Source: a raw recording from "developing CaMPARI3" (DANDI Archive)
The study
CaMPARI is a fluorescent calcium sensor that violet light converts permanently from green to red while calcium is high. Its fluorescence also dims reversibly on binding calcium, the opposite sign to GCaMP. To develop CaMPARI3, the authors expressed CaMPARI1 and candidate variants in mice with viral vectors and compared them by two-photon imaging of living visual cortex.

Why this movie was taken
It is one of many recordings made to compare variants. Here variant 18 was delivered by retro-orbital PHP.N-capsid virus and imaged at 950 nm, 180 µm deep by the recording's name, during visual stimulation (type and timing not stored). Left: fluorescence; active neurons should darken. Right: same area, fall below each pixel's 85th percentile in this clip, in noise units (1 black, 14 white), so a calcium rise would appear white. Faint flickering mottle is noise; movement, bleaching, stray light or vessel shadows can also show. 150 frames, 0.4 s apart (12 raw frames averaged each), 0-59.6 s of the excerpt, smoothed in space and time, no motion or bleaching correction. It is a 172x172 px crop of a 512x512 field, enlarged 2-fold; crop and excerpt were chosen using the authors' traces, so not a random sample. No scale; orientation may be rotated or mirrored.

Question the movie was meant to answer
Does fluorescence change in any cells during the recording, and if so where, when and for how long?

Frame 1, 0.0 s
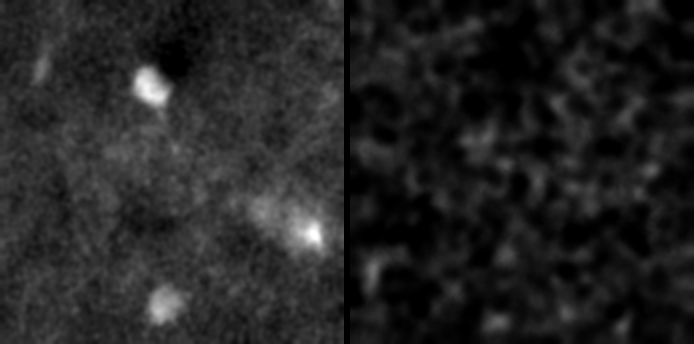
Sparse cells in the visual cortex of a living mouse carry CaMPARI variant 18, delivered through the blood by a PHP.N-capsid virus. At 180 µm, probably upper layer 2/3, most are likely neurons. When such a neuron fires, voltage-gated channels admit calcium, which binds the sensor's calmodulin-peptide domain and reversibly dims its fluorescence; pumps and exchangers then clear the calcium and brightness returns. In other cortical recordings, bursts of spikes give somatic calcium signals lasting from a few tenths of a second to several seconds. The recording tests whether variant 18 reports such activity by dimming during visual stimulation.

Three bodies stand out from a faint meshwork of axons and dendrites: a compact upper cell with a hint of a process below it, a rounder lower cell, and a more diffuse structure with an intense end, perhaps a soma with a dendrite or two overlapping cells. The dark patch beside the upper cell is probably a vessel or unlabelled tissue. Brightness reflects expression as well as calcium, so one frame cannot rank activity. None of the three bodies appears as a distinct patch in the drop map, which shows only weak mottle, so they sit near their own bright baseline, with no sign of a large calcium rise.

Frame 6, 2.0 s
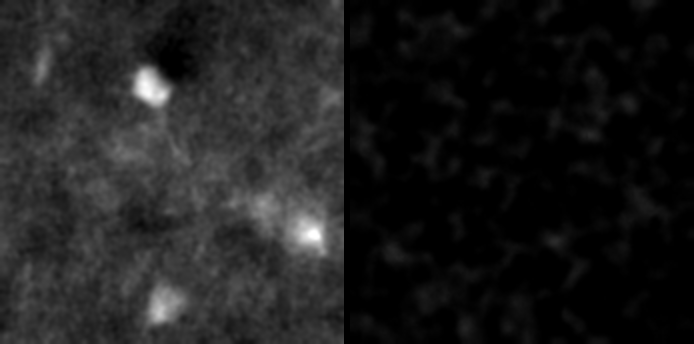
The three cells stay near their bright baseline for these two seconds, so variant 18 in them is probably mostly calcium-free: none dims or forms a patch in the drop map. Brief or single-spike calcium entry could still be too small to detect after averaging and smoothing.

The drop map's weak mottle fades almost everywhere, including between cells, as the tissue brightens by 2-3%. The most strongly labelled neuropil brightens most and the darkest tissue hardly at all, which argues against added background light. Falling calcium in the surrounding axons and dendrites would do this, as would clearer transmission of light through the tissue if blood volume fell. The field does not slide sideways; a small shift in depth remains possible, because the upper cell's thin process, probably a dendrite or axon, becomes traceable further from the soma, the lower cell looks more angular, and the diffuse structure resolves into a compact bright body beside a fainter one. That separation favours two overlapping cells, or a soma with a thick dendrite, without settling which.

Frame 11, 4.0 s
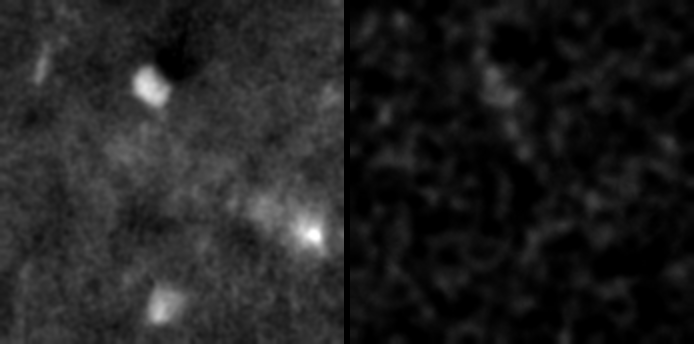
The upper cell dims by about 7% between 2.0 and 4.0 s, the first change in this clip that follows one cell's anatomy. A weak patch appears at the soma's lower edge at about 3.2 s, fills most of the soma by 3.6 s and strengthens a little by 4.0 s, with a beaded trail along the process, which is now barely traceable. Spikes opening calcium channels in the soma and spreading into a dendrite could dim variant 18 this way.

A calcium rise in this cell is the better reading. The soma falls first and furthest, while the tissue loses only about 1.6% and the lower cell under 1%, and neither the field nor the soma's outline shifts measurably. A small change in depth is not excluded, since a thin process leaves focus easily and the lower cell looks blockier. The lower cell and the bright body form no patch, so any calcium rise is confined to the upper cell and is modest.

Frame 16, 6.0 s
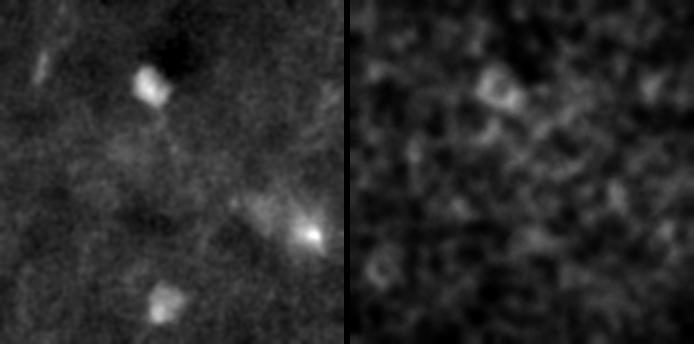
The upper cell dims further until about 5.6 s and then levels off about 11% below its level at 2 s, so its calcium has probably reached a plateau, while the whole tissue now darkens with it. The soma's drop patch strengthens until about 5.2 s, then turns into a rim around a weaker centre by 5.6-6.0 s and has not recovered. A cytoplasmic calcium rise around a nucleus holding little sensor could make such a ring; so could noise or slight defocus.

The process below the soma becomes traceable again as a beaded line while the soma stays dimmed. Dendritic calcium may have cleared first, or focus may have shifted slightly. The tissue between cells loses about 4%, and the most strongly labelled patches lose most. That pattern fits synchronous calcium entry in axons and dendrites, or more blood absorbing light above the plane, and does not fit stray light, which would change bright and dark tissue equally. A faint ring at the lower left has no clear cell under it and may be noise. The lower cell and the bright body still form no distinct patch, so neither shows a clear calcium rise.

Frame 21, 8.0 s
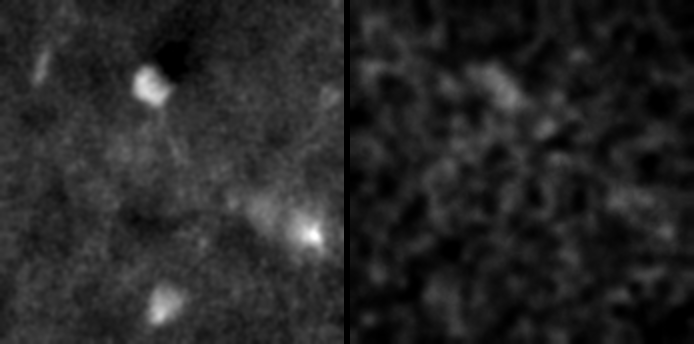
The upper cell only begins to regain brightness, as it would if pumps and exchangers were starting to clear calcium and variant 18 to release it. Its drop patch fills in from a rim by 6.8 s and holds to 7.2 s; after 7.2 s the soma slowly recovers, and by 8.0 s the patch is a weak oblique band. The loss of the rim weakens the idea that it outlined a sensor-poor nucleus.

The tissue brightens at the same time, so part of the somatic recovery is shared with its surroundings. The soma had fallen clearly further than the tissue around it and its outline has not changed in size, so a modest calcium rise lasting about 5 s is likely, with a small change in focus not excluded.

The bright body dims by up to about 8%, with a small patch near its core at 6.4-7.2 s, stronger than the mottle, that fades by 8.0 s. It starts later than the upper cell, so this may be a weak calcium rise of its own. The lower cell forms no distinct patch. The lower-left ring disappears, consistent with noise.

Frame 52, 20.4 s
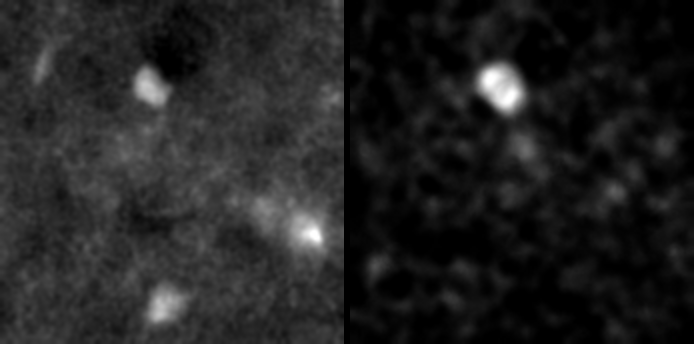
The upper cell now gives the clearest evidence of calcium entry so far: variant 18 dims across its soma three times, once weakly and twice strongly. The weak dip, at about 9.2-11.6 s, comes while the tissue around it stays nearly steady, so it is local to this cell. The soma's drop patch is weak at 12.4 s, intense by 13.6 s, fading through 14.4-16.8 s and gone by 17.6 s. It is still absent at 19.2 s, then intense again by 20.4 s. Onset within about 1.2 s and recovery over roughly 3-4 s fit bursts of spikes opening calcium channels, followed by slower clearance and unbinding from the sensor.

The dimming at 13.6 s comes with mottle across the tissue, so neuropil activity or a blood-volume change probably adds to it. The one at 20.4 s is cleaner: it starts while the surroundings and the other two cells are near baseline. From 19.6 s a weak streak runs from the soma along the process, so calcium probably enters that dendrite too, although the process is then hard to trace and slight defocus is possible.

The bright body dims by about 11% from 13.2 s and recovers only by about 18 s, later than the tissue; this is probably a slower calcium rise of its own. The lower cell shows no clear response.

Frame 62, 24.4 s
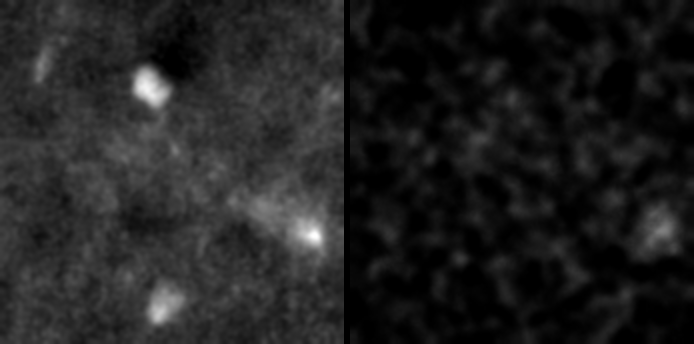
The upper cell nearly completes its second strong calcium event: calcium is probably being pumped out and is leaving variant 18, whose brightness returns. The soma reaches its lowest point at about 20.8 s, roughly 19% below its level before the event. Its drop patch stays intense to 21.2 s, falls mostly between 21.6 and 22.4 s, lingers near mottle level to 23.6 s and is gone by 24.4 s, though the soma is still a few per cent short of full brightness. Half-onset to half-recovery takes about 3 s, slightly longer than for the first strong event.

A faint tail joins the soma to the weak patch below it at 21.2 s, and recovery is last at that lower edge, as calcium entering the dendrite could cause. The process comes back into view from 21.6 s, which fits calcium clearing from it, or a small shift in focus. The tissue dims by about 5% after the soma has already fallen, so it cannot explain the start of the event.

The bright body dims by about 8-9%, starting about 1 s after the upper cell and lowest at 22.4-24.0 s, when the upper soma is already recovering and the tissue has lost only half as much. A separate, slower calcium rise is probable, and it has not fully recovered. The lower cell shows no clear response.

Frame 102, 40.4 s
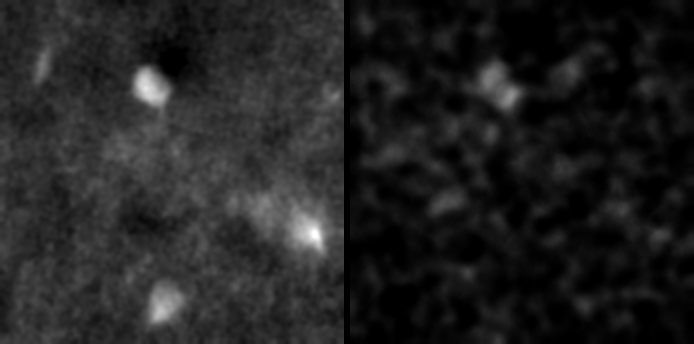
The upper cell probably has two further calcium events. In the first, at about 28-32 s, the soma dims by some 12% and recovers, against about 5% in the tissue; the modest patch is soma-shaped, so a small calcium rise is likely. The second is stronger: variant 18 dims by about 18% across the soma between 36.0 and 37.6 s, as if spikes had opened calcium channels, then stays low to 40.0 s and has only begun to recover by 40.4 s, so calcium entry may have been prolonged.

Both events come as the whole tissue dims from a bright phase, the latest at 33.6-35.2 s. Strongly labelled tissue changes most, which fits neuropil calcium or blood absorption better than background light. The soma falls several times further than its surroundings at 37.6 s, while the lower cell shows no comparable patch, which favours a local calcium signal.

The somatic patch splits into two lobes by 38.4 s, possibly noise or a slight change in focus. A brief streak below it could be a dendrite, but does not clearly follow the visible process.

The bright body has recovered by about 26 s; it dims with the tissue at 28-32 s and slightly more than the tissue from 37 s. A patch to the lower left, present from 37.2 s, overlies only a faint, diffuse body, perhaps an out-of-focus cell responding in this cycle.

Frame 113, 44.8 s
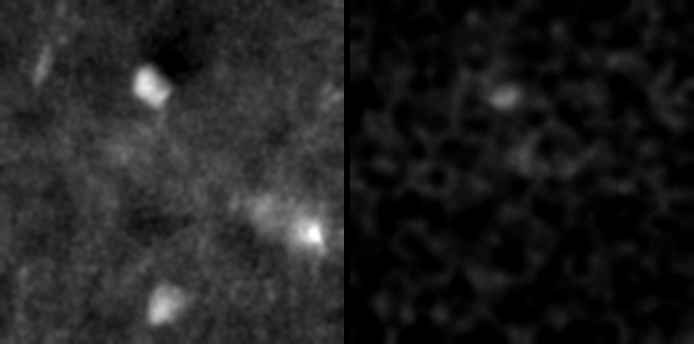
The upper cell ends the calcium event that began near 36.4 s: variant 18 regains its brightness as calcium is presumably pumped out and unbinds. The soma's two-lobed drop patch weakens by 41.2 s, its lower lobe more than its upper, and is gone by 42.0 s. Half-onset to half-recovery takes about 5 s, longer than the 2-3 s of the two strong events before it, as prolonged or repeated spiking would give.

The whole tissue brightens too, and mottle vanishes from 42.0 to 44.0 s, as it did at 33.6-35.2 s. Strongly labelled tissue brightens most, so calcium falling in the neuropil, or less blood absorbing light, fits better than added light from the visual stimulus. The process below the soma also becomes traceable, as its own calcium cleared or as focus shifted slightly.

By 44.8 s the soma has already dropped about 11% from its peak at 43.6 s, most clearly as a small patch at its lower edge, while the tissue has lost under 5% and the process fades. This is probably the start of another calcium rise. The lower cell and bright body show no distinct patch yet, and the lower-left patch has gone.

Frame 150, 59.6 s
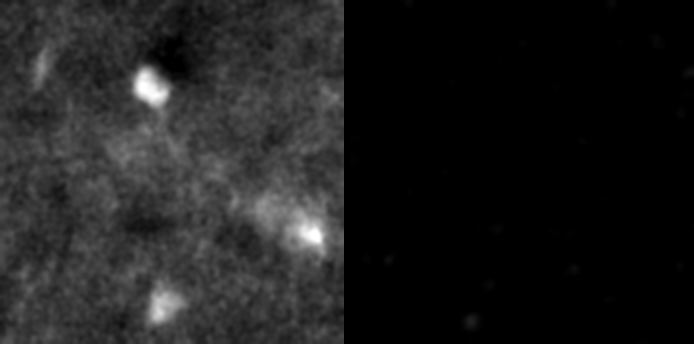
The upper cell goes through another clear calcium event and then a smaller, less certain one, and ends with variant 18 bright, so its calcium has probably returned to rest. The patch at the soma's lower edge spreads over the soma by 45.6 s; the soma is about 18% below its preceding peak at 46.0 s, half recovered by 48.4 s and bright by 50 s. Spikes admitting calcium, followed by clearance, fit this course.

From 52.4 s the soma falls again, by about 12% at 53.6-54.0 s, and recovers by 57 s. The drop map shows little of it because the soma starts this fall brighter than its usual baseline; it exceeds the tissue's loss of about 7%, so a small calcium rise is possible.

The tissue dims in both episodes, most where labelling is strongest, as neuropil calcium or stimulus-driven blood flow could cause; the process below the soma fades and returns in step. The bright body dims by about 10-11% each time, somewhat more than its surroundings. The lower cell forms no distinct patch, and any extra dimming around 46-48 s is weak.

Overall, the upper cell dims in every one of the seven tissue cycles, about 8 s apart, most convincingly near 13, 20, 37 and 46 s. Each fall reverses, consistent with transient calcium binding.

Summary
Three sparsely labelled cells, probably neurons, carry CaMPARI variant 18. When a neuron fires, calcium enters through voltage-gated channels, binds the sensor and dims it; pumps and exchangers then clear the calcium and brightness returns. The upper cell does this convincingly. Its soma dims strongly at about 12.5-17 s, 19.5-24 s, 36.5-42 s and 44.5-49 s, by up to about a fifth of its displayed brightness, with onset in 1-2 s and half-recovery 2-5 s after onset, as bursts of spikes could produce.

Weaker falls at about 3-8.5, 28-32 and 52.5-57 s still exceed the change around the soma about three- to fourfold, so they are probably small calcium rises; a brief dip at 9-11.5 s occurs while the tissue is nearly steady. The field does not slide sideways, though a small change of focus is not excluded. The cell ends as bright as it began, so these changes are reversible, with little sign of lasting bleaching.

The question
Yes, clearly in one cell and probably in a second. The upper soma loses fluorescence in repeated episodes lasting about 2-5 s at half depth. The 20.4 s frame is the best evidence: the whole soma fills the drop map while the surroundings and other two cells stay near baseline. Measured from the brightness just before each fall, the drops near 37 and 46 s are almost as large; the one near 13.6 s starts from an already lowered baseline. The bright body dims by about 8-11% in most cycles, often later and more slowly than the upper cell and by more than its surroundings, so it probably has weaker calcium rises. The lower cell shows no clear response beyond the tissue's own dimming.

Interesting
1. The upper cell and the tissue dim every 8.0 s, with unequal strength in the soma. A second recording of this mouse at another depth has the same 8 s tissue rhythm, and in both the tissue starts to fall about 4 s into each cycle counted from the start of the recording. Recordings from other mice show a much weaker rhythm with similar timing. A free-running vessel rhythm would not keep such timing, so the visual stimulus probably sets it. A CaMPARI study in mouse visual cortex used 4 s gratings followed by 4 or 8 s of grey (PMC9871923), which would fit if the same protocol was used here. Unequal responses could then reflect preference among directions. Stimulus times with shuffled order and blank trials would test it.

2. The tissue dims most where labelling is strongest and hardly at all in the dark vessel-like patch, which does not fit screen light. Synchronous activity in axons and dendrites would do this; in other work neuropil responds to gratings more reliably than nearby cells (PMC5519560). But gratings also lower the signal of calcium-insensitive GFP in visual cortex, through blood flow (PMC12119086), so part of it could be haemodynamic. The lower cell loses a smaller fraction than the tissue, so one uniform loss of light is not the whole cause. A co-expressed calcium-insensitive fluorophore would separate these.

3. The lower cell stays quiet while the upper cell responds. It may prefer other stimuli, be a non-neuronal cell, or contain sensor that responds poorly; this is a guess. More stimuli, cell-type markers and photoconversion during strong activation would help separate these.

